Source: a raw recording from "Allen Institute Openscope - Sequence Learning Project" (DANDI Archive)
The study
Head-fixed mice on a running wheel passively watch three 2 s greyscale natural movie clips (A, B, C) while two-photon microscopy images visual cortical areas. Random-order sessions come before and after training sessions with fixed order A-B-C. The collection was made to ask whether cortical neurons come to predict a learned sequence, and whether this is common to several areas.

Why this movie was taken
One of many recordings, not chosen for what it shows and possibly uneventful. Training session, repeats 140-150 of 500, 14 min in; one earlier training session. Awake female mouse 677038, 103 days, Cux2-CreERT2;Camk2a-tTA;Ai93 (GCaMP6f in upper-layer excitatory neurons, brighter when a cell fires). Lateromedial area (LM), 251 µm deep, single plane. Left: fluorescence, fixed contrast. Right: same field as dF/F over each pixel's clip median, 0% black to +51% white, more smoothed; sustained signal is absorbed in the baseline. Speckle is noise. 142 frames, about 0.42 s apart (4 raw frames averaged), 0-59.26 s; 1.18 µm per pixel. Motion-corrected by the authors; bleaching uncorrected. Clips back to back: A from -1.2 s, B 0.8, C 2.8, repeating every 6 s. Running speed (cm/s, 3 s means from 0 s): 59 55 6 49 47 18 21 55 44 54 52 48 60 52 57 16 0 0 2 14.

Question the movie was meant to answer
Which cells change in brightness, when, and is there any relation to clip or running?

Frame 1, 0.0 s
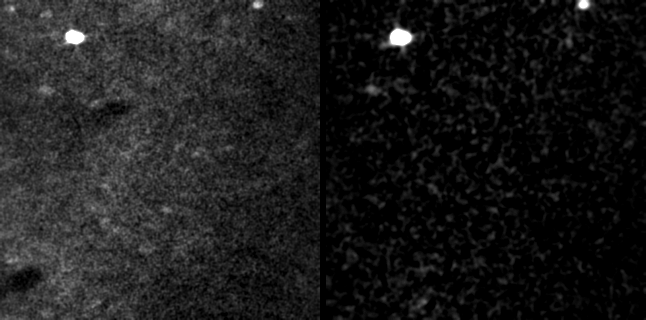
This is a plane about 251 µm deep in area LM, a higher visual area that receives input from primary visual cortex. The labelled cells are upper-layer excitatory neurons, which combine visual drive with recurrent and feedback input and with running- and arousal-related modulation. Spikes open voltage-gated calcium channels, and calcium binding brightens GCaMP6f. The rise is fast, but the decay takes several hundred milliseconds, so one burst can span several of these averaged frames. The experiment asks whether repeated A-B-C order teaches such neurons to anticipate the next clip; this minute can show only whether firing recurs at a particular phase of the 6 s cycle or follows running.

Now, 1.2 s into clip A with the mouse running fast, activity is sparse. One soma in the upper left is far above its own clip median, with faint extensions that are probably proximal dendrites. A second cell at the upper edge is also elevated, and a weaker spot below the first may be another. Most of the population stays near baseline within dim neuropil, and the dark ovals are probably blood vessels, which lack indicator. Both bright cells were already active when the recording began, so their onset, and any link to clip A or running, cannot yet be judged.

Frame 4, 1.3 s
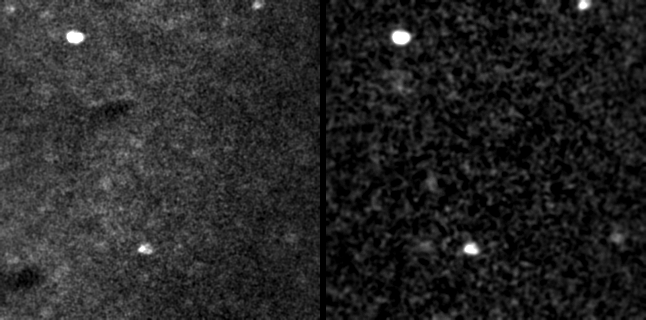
Different neurons take brief turns firing while the upper-left cell stays bright. Late in clip A, at 0.4 s, a previously quiet soma left of centre flares, then falls sharply by 0.8 s and almost reaches baseline by 1.3 s. That fast rise and sub-second decay suggest a short spike burst, with calcium then being cleared and released from GCaMP6f. By 0.8 s, a soma further down has become strongly active with a weaker neighbour beside it; the neighbour fades by 1.3 s, but the stronger cell persists, either from continued firing or a larger calcium load.

The second onset falls at the A-to-B switch, so each frame's averaging leaves late A and early B equally possible. The upper-edge cell dips and then brightens again, perhaps through renewed firing, though its edge position makes residual motion a concern. Running averages about 59 cm/s here, so a steady high-speed state alone does not explain these staggered onsets. Later cycles must show whether they are clip-locked.

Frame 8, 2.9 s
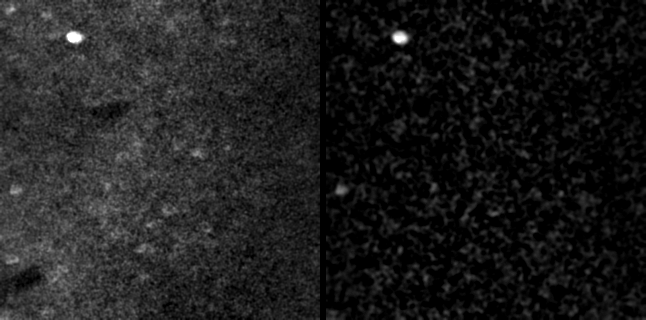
Clip B passes with the population mostly falling quiet. The lower soma that became active around the A-to-B switch dims sharply by 1.7 s, is faint at 2.1 s and is back near baseline by 2.5 s. That suggests its firing largely stopped and calcium was cleared, so its activity was brief rather than sustained through B. The upper-edge cell loses about two thirds of its signal in one frame and is near baseline by 2.5 s, a decay that ordinary calcium clearance can explain, though it sits at the border.

The upper-left cell outlasts them all, probably through repeated firing, although unusually high resting calcium in an unhealthy cell would look similar. A process below it is faintly visible at 1.7 s, probably a proximal dendrite.

The whole field dims at 2.5 s, but the vessels, which hold no indicator, darken with it, so stray light from the stimulus screen probably changed rather than neuropil firing. At 2.9 s, just after C begins, a soma at the left edge rises modestly, standing out from its surroundings as a probable short response. Running stays fast, giving no matching speed change.

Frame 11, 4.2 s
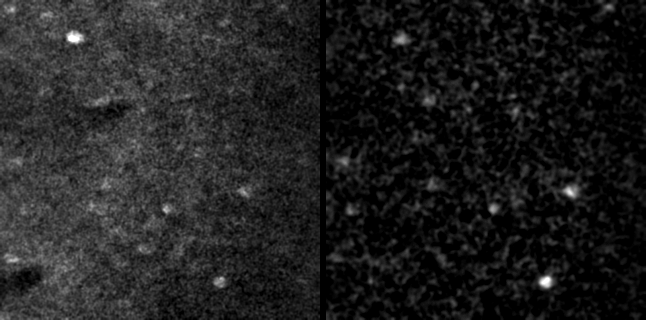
Clip C coincides with a run of short, staggered bursts in different neurons, ending the lull during B. The left-of-centre soma that fired at 0.4 s lights up again at 3.4 s, about 0.6 s into C, holds through 3.8 s and drops by 4.2 s, so it has fired in two different clips. A central soma flares at 3.8 s and has lost most of its signal by 4.2 s, when two more fire, one right of centre and one lower right; a left-side soma and one beside the upper vessel rise weakly then. Each may respond to a different moment in the clip, but ongoing recurrent activity could also produce such a succession, and one pass cannot separate them. Running stays fast, at about 55 cm/s.

The upper-left cell's dF/F falls steadily while its raw signal stays bright, so its calcium is probably declining toward an already high baseline. The left-edge rise at 2.9 s is gone by 3.4 s, so it was brief.

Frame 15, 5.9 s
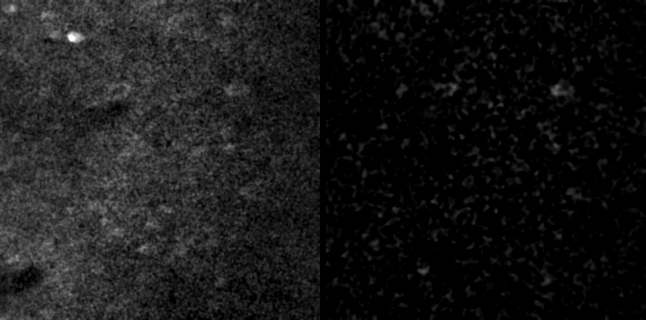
The C-phase bursts end and the population goes quiet early in the next clip A. The two cells that fired at 4.2 s fade: the one right of centre is weak by 4.6 s and the stronger lower-right one is near baseline by 5.0 s, consistent with short bursts followed by calcium clearance. A soma left of centre, different from the one active at 3.4 s, takes a brief turn at 4.6 s, late in C, and the soma beside the upper vessel stays weakly active to the end of C. An upper-right soma emerges faintly then, is clearer at 5.0 s, just after A begins, and stays weakly elevated.

From 5.5 s the field falls below its median and the indicator-free vessels dim too, so less stray screen light during this part of A is likelier than a drop in neuropil firing. The lack of bright somata is still real, because a flare would stand out against this background. Running averages 55 cm/s here but only 6 over the next 3 s, so braking could contribute, though its onset is unresolved.

The upper-left cell is back near its median yet still bright, so high resting fluorescence explains most of its brightness better than the continuous firing I suggested. Early A was not recorded last cycle, so clip-locking remains untested.

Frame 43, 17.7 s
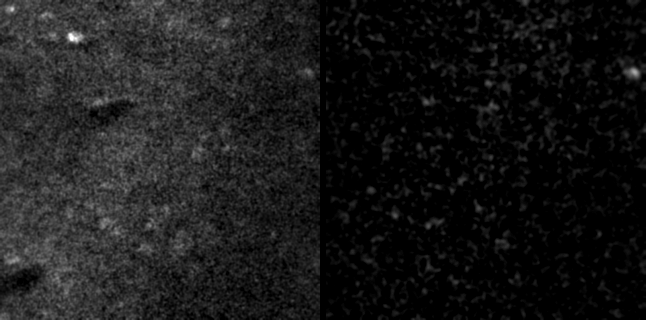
The upper-left neuron fires again, and other neurons begin to return at the same point of the 6 s cycle. Its dF/F climbs from 7.1 s, jumps in mid-B at 8.0 s as a process below it lights up, and takes until about 12 s to fade, so high resting fluorescence does not mean silence. A left-side soma peaks at 7.1 s, an upper-edge soma at 8.0 s and a soma right of centre at 8.4 s, all while running averages only 6 cm/s, so fast running is not required.

The central soma of 3.8 s fires again at 9.7 s, about 1 s into C. The soma beside the upper vessel flares at 10.1-10.5 s and again at 16.4 s, starting late in C both times, as its weak rise at 4.6 s did. The left-of-centre soma of 0.4 s fires late in A again at 12.2-12.6 s, with weaker cells including two at lower right. Such repeats suggest responses to particular moments of the clips.

The responses are not dependable: a different upper group lights up late in B at 14.3-14.7 s, and C at 15.6 and 16.0 s is nearly silent before the vessel soma fires. Running averages 18 cm/s then, so lower arousal could contribute. A right-edge cell is active at 17.7 s.

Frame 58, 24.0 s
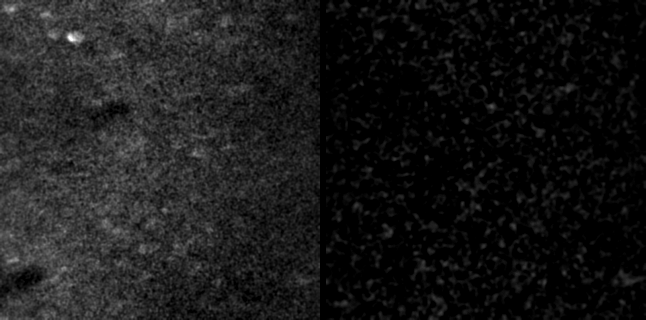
Several neurons return at phases they used before, although each skips cycles. The left-of-centre soma stays silent late in A at 18.5 s, after flaring at 0.4 and 12.6 s, so that response is unreliable. The field is dim then, but the vessels dim with it, so stray screen light explains this and would not hide a strong flare. An upper-right soma that rose at 18.1 s is active again through 19.8 s in B, and at 20.2 s the upper soma of 14.3 s fires again, both times about 1.5 s into B.

A left-edge cell starts at 20.6 s, at the very end of B, peaks at 21.0 s and has only a trace left by 21.9 s, a strong burst followed by calcium clearance; it had risen weakly at 14.7 s, also late in B. The left-edge rise at 2.9 s came from another soma nearby. The weaker soma right of centre is the one that fired at 8.4 s.

Late in C, at 22.3 s, the lower-right soma of 4.2 s fires again, 1.5 s into the clip each time. The left-side soma that rose with it then, and again at 10.5 s, also joins. Firing then stops in the next A. Running averages 21 cm/s over 18-21 s and 55 over 21-24 s, covering both these bursts and the silence, so speed alone does not set activity.

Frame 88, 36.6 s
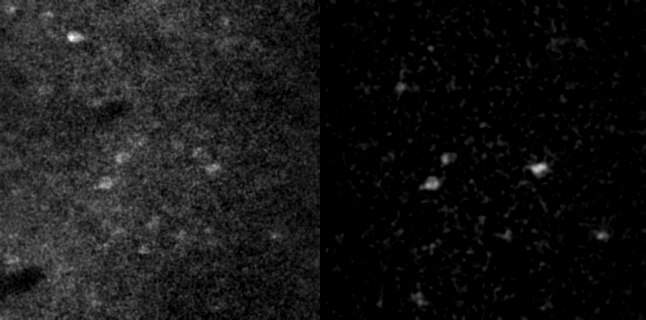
Neurons keep firing briefly, and recurrence at fixed points of the cycle is now clear for several of them. At the A-to-B switch a lower soma fires strongly at 24.8 s and again at 30.7-31.1 s, fading through B each time; it is the weaker neighbour that rose at 0.8 s, and it skipped the three switches between. The left-edge soma of 2.9 s fires again just after C begins, at 26.9 s. The lower-right soma returns late in C at 28.2-28.6 s, and at 34.5 s the left-side soma bursts at that phase with the lower-right one weak. The soma beside the upper vessel comes late this time, peaking at 29.4 s, just inside A.

Late in A, at 36.6 s, the left-of-centre soma fires with a stronger cell right of centre and a weak one at lower right, the same three that were active at 12.6 s; a second left-of-centre soma joins. None did so at 18.5, 24.4 or 30.3 s. So a clip moment probably drives a small group, but only in some cycles.

The diffuse rise during B also appears in the vessels, so it is probably stray screen light. Running stays near 44-55 cm/s, so speed changes do not explain which cell fires when.

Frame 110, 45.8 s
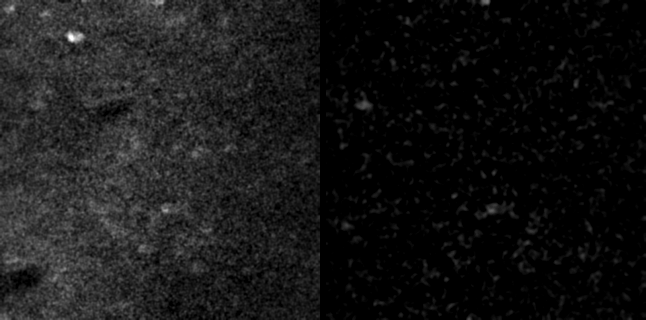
This cycle and a half repeats many earlier pairings of cell and clip phase. The lower soma fires at the A-to-B switch for a third cycle running (37.0 s), with a neighbour that was active at 13.0 s. Late in B, at 38.2-38.7 s, the upper-edge soma of 8.0 s fires strongly, followed by two left-side somata that had fired together at 14.7 s; one is the left-edge cell of 21.0 s. The left-of-centre soma of 36.6 s is weakly active at 39.5 s, 0.7 s into C, close to its phase at 3.4 s, so it favours two moments in the cycle.

The soma beside the upper vessel starts at 40.3 s, late in C, dims by 41.2 s and is nearly gone by 42.0 s, with the left-side and lower-right late-C cells rising alongside. It started late in C at 10.1 and 16.4 s too. Because it rises before A appears, late C images could drive it, or it could anticipate A; a fixed order cannot separate these.

At the next A-to-B switch, near 42.8 s, the lower soma barely responds. The upper-edge soma fires again late in B at 44.1 s, and at 45.0 s the central soma and two left-edge cells join just after C begins, mostly fading by 45.8 s. Running stays at 52-60 cm/s until 45 s, then falls to 16, so these differences arise with little change in speed.

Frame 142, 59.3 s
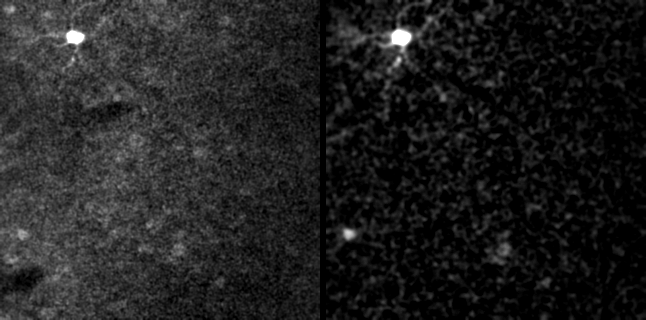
Locked responses carry on as the mouse slows, activity thins while it stands still, and then the upper-left neuron bursts again. The soma beside the upper vessel fires late in C at 46.2-46.7 s, with running down to 16 cm/s. With the mouse still, 48-54 s holds only faint or weak events, including a weak rise of the lower-right soma at 52.5 s, late in C. This one stop agrees with movement or arousal raising LM activity, but slow loss of response to a repeated clip could look the same.

Running is not required for firing: at 0-2 cm/s a soma fires late in A at 54.6 s and decays through B. It sits about 20 µm from the recurring left-of-centre soma, so it is a different cell and does not extend that cell's late-A response. The left-edge cell of 21.0 s fires at the B-to-C switch (56.7 s). Late in C a right-of-centre soma fires at 58.0 s, then the lower-right soma and a neighbour at 58.4 s, as running resumes (averaging 14 cm/s). The right-of-centre and lower-right cells are the pair that fired at 4.2 s.

Half a second into A, at 59.3 s, the upper-left soma rises far above its clip median and several proximal dendrites light up, probably through back-propagating spikes opening calcium channels; a lower-left soma joins. Its earlier burst began in B and most A clips passed without one, so this cell is not clip-locked.

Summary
Upper-layer excitatory neurons in LM integrate visual, recurrent and state-related input, and each spike burst briefly loads the soma with calcium that GCaMP6f reports. Over this minute firing was sparse: one to a few somata flared, most faded within about a second, and different neurons followed. The succession was not random. About a dozen somata returned at their own point of the 6 s A-B-C cycle in three or more of about ten cycles, each skipping some. Together they cover several moments of the cycle, with most bursts late in C.

The upper-left neuron had three bursts: one under way at 0 s, one climbing from 7.1 s and fading by about 12 s, and one at 59 s. Between them it stayed visible through high resting fluorescence. The field's overall brightness also followed the clips, but the indicator-free vessels changed with it, so this is probably stray screen light rather than neuropil activity.

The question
Yes for the clips, unresolved for running. The clearest locked cells are a lower-right soma, active 1.4-1.7 s into C in at least seven of ten cycles (4.2, 22.3, 28.2, 34.5, 40.3, 46.2, 52.5, 58.4 s, several weak); a left-side soma at the same phase in seven; a soma beside the upper vessel starting late in C (strongly at 10.1, 16.4, 40.3 and 46.2 s, once just inside A at 29.0 s); a lower soma at the A-to-B switch (0.8, 24.8, 31, 37 s); an upper-edge soma in the second half of B (strongly at 8.0, 38.7, 44.6 s); and a left-edge soma at the B-to-C switch (weakly at 14.7, then 21.0, 38.7, 45.0, 56.7 s). A left-of-centre soma fired late in A at 0.4, 12.6 and 36.6 s; the 54.6 s flare was another cell. Activity patterns resembled each other 6 s apart, whereas a random-order recording from the same mouse showed no such 6 s recurrence. The upper-left cell's bursts fell in A, B and A, so it is not clip-locked.

Bursts were fewer when the mouse stood still (48-54 s), but the link with speed across the minute is weak and rests on one stop. Several cells fired at 0-6 cm/s, so fast running is not required. Elsewhere the sign of the running effect varies among higher visual areas, while running makes responses more reliable (PMC8967903). Learned prediction cannot be tested here, because a fixed order ties each image to its place in the sequence.

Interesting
First, locked neurons keep their timing but often skip or weaken. In mouse V1, repeated natural movies also evoke sparse episodes with precise timing and variable strength (PMC8397750). Variable arousal, adaptation or recurrent state could set which cycles succeed. Confidence in the timing is high, in the cause low. Traces across all 500 repeats, with running and pupil size, would test it.

Second, the soma beside the upper vessel usually starts in the last half second of C, before A appears. Late C images are the simplest drive, but anticipation of A would look the same. Confidence in prediction is low. The same cell in random-order sessions, where C is not always followed by A, would decide it.

Third, the upper-left soma's second transient takes 3-4 s to fade, while most others take about one. Continued firing, strong calcium buffering by abundant indicator, or impaired clearance could explain it. Signal in the process below lasts only a frame or two near 8 s; dendrites may clear calcium faster because of their high surface-to-volume ratio, or dim processes may sink into noise sooner. Faster imaging of soma and dendrites with paired electrical recording would separate these.

